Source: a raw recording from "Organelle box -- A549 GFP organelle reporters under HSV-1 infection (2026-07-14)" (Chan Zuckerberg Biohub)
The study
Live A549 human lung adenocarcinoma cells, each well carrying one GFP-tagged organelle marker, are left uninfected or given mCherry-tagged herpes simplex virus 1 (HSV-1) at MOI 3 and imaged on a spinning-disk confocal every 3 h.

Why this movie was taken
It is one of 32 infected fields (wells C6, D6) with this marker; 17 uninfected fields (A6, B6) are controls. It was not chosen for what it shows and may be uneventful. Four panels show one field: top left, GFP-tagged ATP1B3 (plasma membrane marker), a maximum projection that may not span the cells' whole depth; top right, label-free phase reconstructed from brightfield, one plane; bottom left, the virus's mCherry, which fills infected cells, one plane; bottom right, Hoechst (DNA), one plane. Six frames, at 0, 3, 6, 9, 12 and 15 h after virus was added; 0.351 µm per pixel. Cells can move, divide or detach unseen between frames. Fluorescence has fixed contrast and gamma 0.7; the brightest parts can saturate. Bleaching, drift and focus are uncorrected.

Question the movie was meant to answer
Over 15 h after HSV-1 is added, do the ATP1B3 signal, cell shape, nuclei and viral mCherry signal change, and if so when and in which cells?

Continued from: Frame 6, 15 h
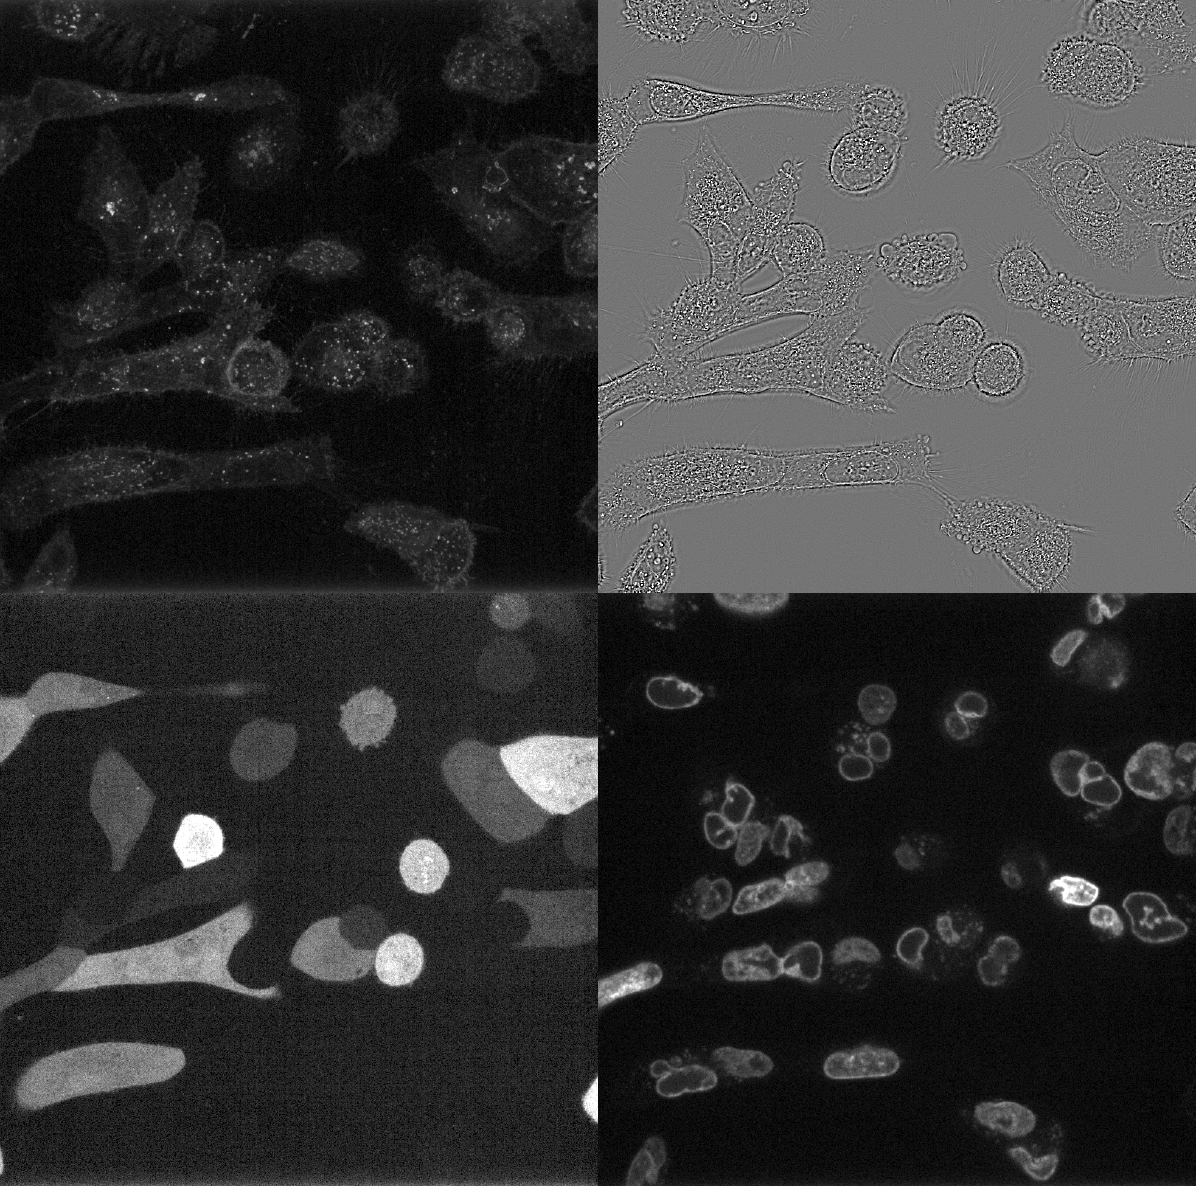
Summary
HSV-1 delivers its genome to the nucleus, expresses genes in a cascade and replicates DNA in nuclear compartments; mCherry reports viral expression, and ATP1B3 marks Na⁺/K⁺-ATPase at the cell surface and in internal puncta. At 0 h these A549 cells formed a flat sheet with broad contacts. By 3 h one cell had retracted onto long fibres, still without detectable mCherry. The first clearly positive cell appeared at 6 h, already compact, as several negative neighbours rounded and the sheet opened. By 9 h several cells were positive, and DNA lined the nuclear rim in rounded ones and in a barely positive spindle cell, probably displaced by replication compartments. At 12 h reporter appeared in cells already weakly rimmed and in cells still spread. By 15 h expression had surged in some lower-sheet cells and little in the upper-gap cell, rimmed nuclei were widespread, and the sheet had become strands and isolated cells. Some cells remained negative. ATP1B3 fell throughout, far more than in uninfected wells, while edges and puncta persisted.

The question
The movie, read against three uninfected fields from two wells, answers most of it. Viral mCherry clearly changes: absent at 0 and 3 h, clear in one cell at 6 h, several at 9 h, and many, at very different levels, by 12–15 h. Nuclei clearly change from 9 h, when DNA rims appear in positive cells and weakly in a few not yet positive; irregular nuclei at 0 h are not evidence of infection, and sharp rims stay uncommon in uninfected fields. Shape changes from 3 h in one cell and mainly from 6 h, through retraction, rounding and lost contacts: cell cover fell from about 84% of the field at 3 h to 59% at 15 h, while uninfected sheets closed their gaps. Infection is therefore the likely cause, although some positive cells stay spread and some rounded cells stay negative. ATP1B3 per area of cell fell about 43% by 6 h and 76% by 15 h, against 11–22% and 22–29% in uninfected fields, and by 77–78% in two other infected fields. Bleaching thus explains only part. The loss occurs in mCherry-negative cells too, so it does not need detectable reporter, and its mechanism is not shown.

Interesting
1. Chromatin rims may precede clear mCherry. The upper spindle cell had a sharp rim at 9 h with barely detectable reporter, and the right-margin cell's neighbour and a central-gap cell had weaker rims with none, all brighter at 12 h. Tentative, because the reporter-negative rims are faint; image every 20–30 min with a tagged ICP8 or ICP4, with and without a viral polymerase inhibitor.

2. Bright and dim or negative cells keep sharp mCherry borders at 12–15 h, and positive cells curve around neighbours: the right-margin cell at 9 h, the elongated central cell at 12–15 h and the right-hand spread cell at 15 h. This suggests touching cells have not fused, and perhaps that a neighbour rests against or is partly enclosed by a positive cell. Fairly sure there is no cytoplasmic mixing at these borders, unsure of enclosure because mCherry is one plane; test with z-stacks and mixed-colour cells.

3. Several multilobed nuclei show a separate DNA rim around each lobe (upper-gap cell from 9 h, compact pair at 12 h). Lobes may each host viral replication, or all chromatin may collapse outward. Tentative; label viral DNA with EdC and stain ICP8 and lamin.

4. ATP1B3 falls before most cells show reporter, and as far in negative cells as in positive ones. Host shutoff by particle-borne vhs could stop pump replacement, or the negative cells could be infected but slow. Fairly sure of the loss, unsure of the cause; compare a virus lacking vhs, and measure surface pump by antibody.

